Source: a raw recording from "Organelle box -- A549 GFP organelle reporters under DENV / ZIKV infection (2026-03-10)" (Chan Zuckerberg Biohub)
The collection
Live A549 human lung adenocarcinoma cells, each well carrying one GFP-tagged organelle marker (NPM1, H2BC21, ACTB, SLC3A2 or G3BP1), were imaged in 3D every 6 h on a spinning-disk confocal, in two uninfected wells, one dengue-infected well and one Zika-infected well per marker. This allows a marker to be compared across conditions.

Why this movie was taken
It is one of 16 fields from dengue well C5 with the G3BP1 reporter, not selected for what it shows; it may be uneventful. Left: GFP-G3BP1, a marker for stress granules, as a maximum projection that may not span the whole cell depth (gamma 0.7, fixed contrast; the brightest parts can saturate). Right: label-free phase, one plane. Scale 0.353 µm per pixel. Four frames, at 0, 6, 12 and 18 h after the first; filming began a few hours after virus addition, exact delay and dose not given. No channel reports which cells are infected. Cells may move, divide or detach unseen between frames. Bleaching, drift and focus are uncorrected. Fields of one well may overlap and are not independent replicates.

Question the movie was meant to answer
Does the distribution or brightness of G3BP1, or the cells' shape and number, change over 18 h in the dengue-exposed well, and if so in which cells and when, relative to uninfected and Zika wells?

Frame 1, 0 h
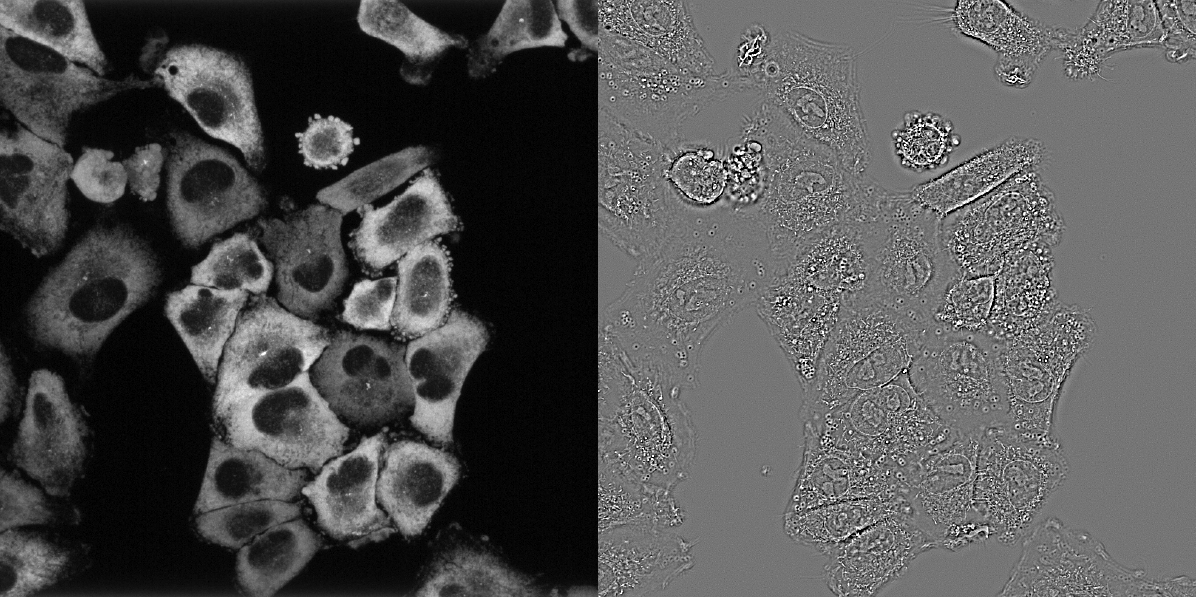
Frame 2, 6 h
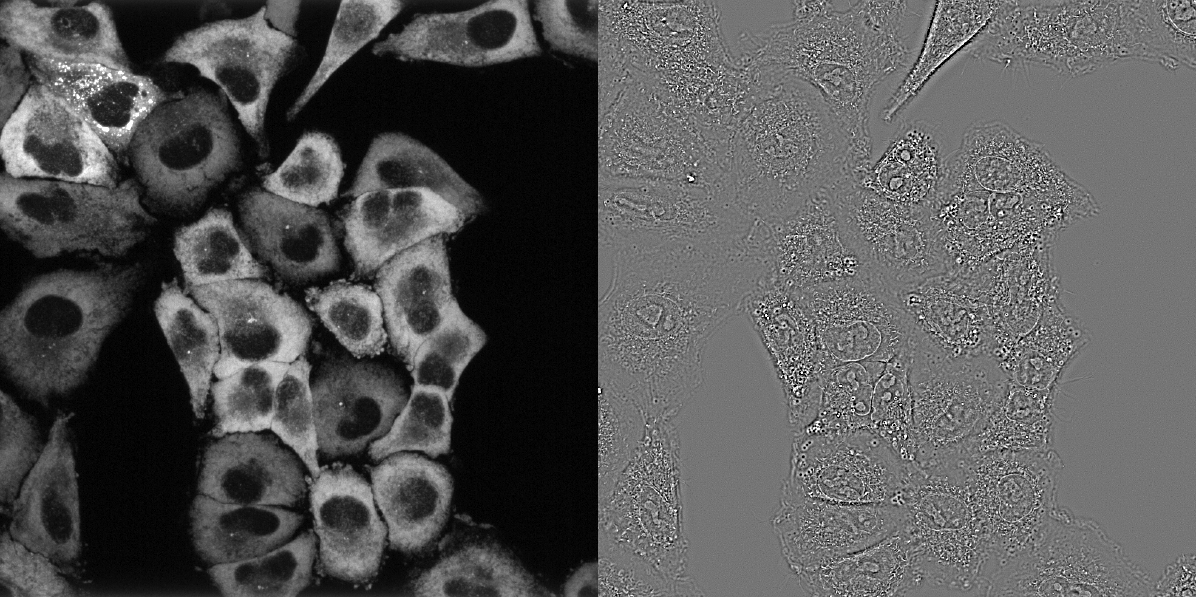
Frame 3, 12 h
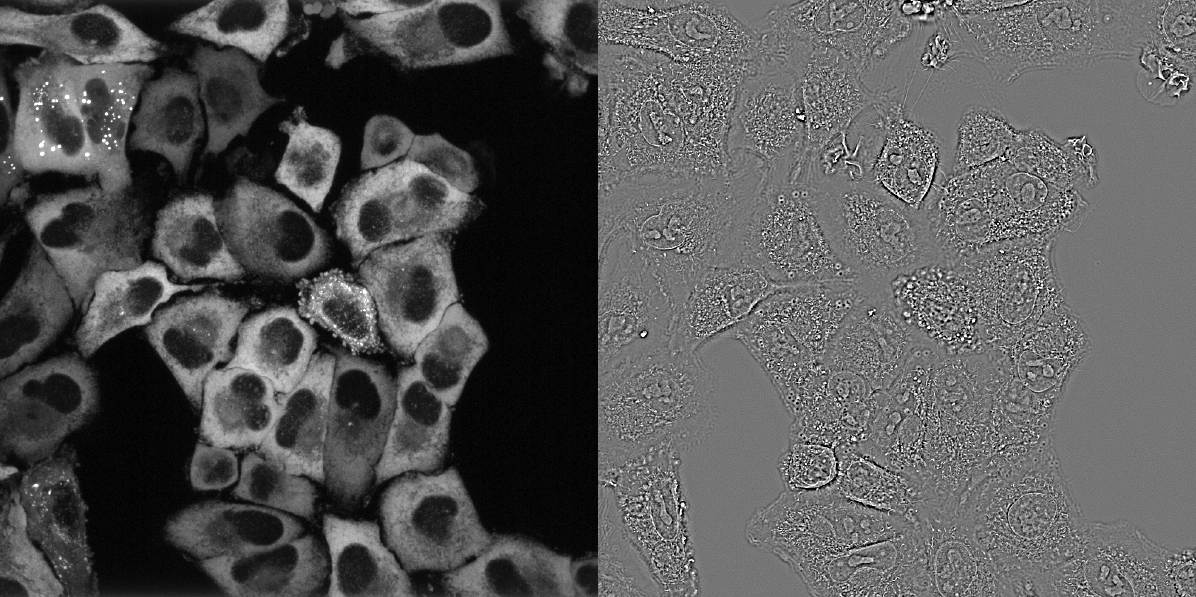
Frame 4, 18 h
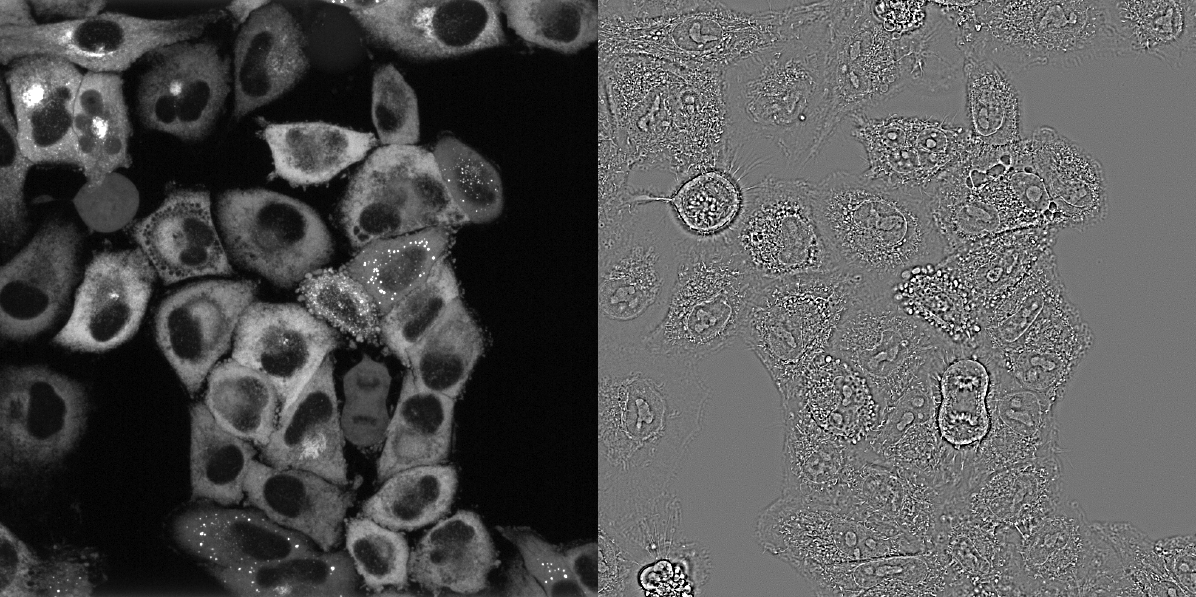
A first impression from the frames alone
Scattered round granules give way to one ragged juxtanuclear G3BP1 cluster per cell. Seen: at 12 h these cells hold many discrete round granules around both nuclei. At 18 h almost all are gone, and each cell has one dense, grainy, irregular cluster beside its nucleus, with only fine puncta elsewhere. Known: fusing liquid granules should give fewer, larger, round drops. Inference: a ragged mass of unfused grains suggests transport toward the microtubule-organising centre, an aggresome, or capture on perinuclear viral ER membranes, not simple coarsening. The 6 h gap cannot separate inward movement from dissolution and re-formation.

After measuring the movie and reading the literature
Dengue-exposed cells swap scattered granules for nuclear-side cluster
In two touching cells from a dengue-exposed well, many small round drops of the stress-granule protein G3BP1 seen at 12 h were mostly replaced at 18 h by one rough cluster beside each nucleus; what moves or holds the protein there was not tested, and some neighbouring cells gained a cluster with no drops seen 6 h before.

The tests that would settle the mechanism could not be run: there is no ER, viral or centrosome marker, no z-stack, and nothing between frames 6 h apart. What follows is morphology.

G3BP1 normally lies diffusely in the cytoplasm and condenses into stress granules, or RNase L bodies, when translation stops or RNA is cut. In 2 of 2 named cells, round granules around the nuclei at 12 h are largely replaced at 18 h by one ragged mass beside each nucleus. With cells outlined by hand, the largest object grew from 10.2 to 54.3 and from 5.4 to 30.2 square um, taking 88% and 57% of the bright excess. The second cell is thus a partial case. The cores saturate and the image is a maximum projection, so granules stacked in depth could mimic a ragged mass.

The structures go with virus-exposed wells. By eye, clusters occur in 2 of 2 other dengue fields and 0 of 2 uninfected fields; a Zika field has round granules, loose grain clusters and one compact mass. Spot counts rose from 0 to 18 h in three dengue fields (90 to 239, 79 to 243, 89 to 183) and one Zika field (71 to 266), but not consistently in uninfected ones (48 to 62, 74 to 60). The dengue fields share one well, so they are not independent cultures.

The switch is not a rule. Of 6 granule-bearing dengue-well cells followed, 3 ended with a compact cluster, including one in DENV_6 that passed through perinuclear grains; the others ended with fine perinuclear signal, a loose patch, or spots unchanged. Five cells, one of uncertain identity, gained a cluster without granules 6 h earlier. So visible granules seem neither sufficient nor clearly necessary, although short-lived ones could be missed. In 3 of 3 such cells measured, the later site was G3BP1-poor at 12 h, without a comparison set.

I favour filling of a juxtanuclear compartment, likely viral ER (about 45%). Zika compartments converge beside the nucleus and dengue uses perinuclear ones; G3BP1 colocalises with Zika dsRNA. Gathering at an aggresome-like body (about 30%) is a close rival and may be the same structure. Tiny juxtanuclear dots in uninfected cells could be its seed. Coarsening is less likely.

The record reports no result. G3BP1 at flavivirus replication sites is known (PMC6613768); what remains new is the same-cell change in three live dengue-well cells. It is a new case of a known kind, of moderate interest.

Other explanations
1. Transport of granules to the microtubule-organising centre or an aggresome-like body (about 30%). For: single, eccentric and juxtanuclear; the DENV_6 cell shows perinuclear grains at the middle frame; uninfected and 0 h cells often have one or a few tiny juxtanuclear bright dots, a possible pre-existing seed; aggresome-like replication clusters in A549 with West Nile and Zika. Against: 5 cells had no granules 6 h earlier, though short-lived granules could be missed. No marker. It may be the same structure as the favoured compartment.
2. Dissolution, then a second wave of stress granules or RNase L bodies packed beside the nucleus (about 12%). For: the 6 h gap; Zika cells hold grain clusters and peripheral round granules together at 12 and 18 h. Against: a near-continuous mass in the pair, as far as saturation lets one see.
3. Simple coarsening of liquid granules (about 8%). For: fewer, larger objects. Against: ragged outlines (solidity 0.77, 0.87). Stacking in depth not excluded.
4. Reporter aggregation, dying cells or imaging artefact (about 5%). For: GFP fusion of unknown expression, saturation. Against: 0 of 2 uninfected fields with the same reporter and display; the pair stays spread.

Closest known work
Nearest: PMC6613768 (opened, passages): Zika in Huh7, fixed; G3BP1 strongly colocalises with dsRNA and is isolated with replication complexes. Same: G3BP1 at replication sites. Differs: virus, cell line, fixed. Left as new: the change from granules to a juxtanuclear cluster in the same live cell, in a dengue-exposed well (3 cells).
PMC10754076 (opened, passages): live ER imaging in Zika-infected cells; compartments merge, move inward and converge beside the nucleus from about 16 to 28 h, independent of microtubules and actin; dengue also replicates in perinuclear compartments. Differs: ER marker; no G3BP1 match in the passages searched.
PMC13288479 (opened, passages): West Nile and Zika in A549; aggresome-like replication clusters at the MTOC, dependent on microtubules and HDAC6; G3BP1 granules in about 30% of West Nile-infected cells. Differs: virus; no G3BP1 cluster in the passages read.
PMC4081823 (opened, passages): dengue-2 in HuH-7; G3BP1 colocalises with viral RNA, no increase in stress granules, unlike here.
PMC11234502, PMC10830107 (opened, passages): flavivirus stress granules and RNase L bodies; no dengue perinuclear cluster found in the passages.
PMC13336449 (opened, passages): Zika/dengue sfRNA in P-bodies and RNase L bodies in A549.
PMC8857493 (abstract only): flavivirus VCP-NPL4-driven stress granule disassembly. PMC12282152 (abstract only): an arterivirus recruits G3BP1 to replication sites.

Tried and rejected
Automatic cluster detection failed its control: three versions and a bright-blob count flagged many places in 0 h and uninfected frames, so clusters are scored by eye, unblinded. Box measurements included neighbouring cells and were replaced by outlines. A mass balance was rejected because of saturation and projection. A claim that dengue clusters are more compact than Zika ones was dropped: one Zika cell at 12 h (about 95,118) has a compact bright mass. Sharp-spot counts are not a steady rise: DENV_6 23, 111, 73, 113 and Zika 3, 21, 160, 144; saturated pixels fell in DENV_6 from 473 at 6 h to 281 at 18 h. A check's last lines were truncated and are not used. Not run: blinded scoring of all cells, nucleus/cytoplasm ratio, remaining listed fields.

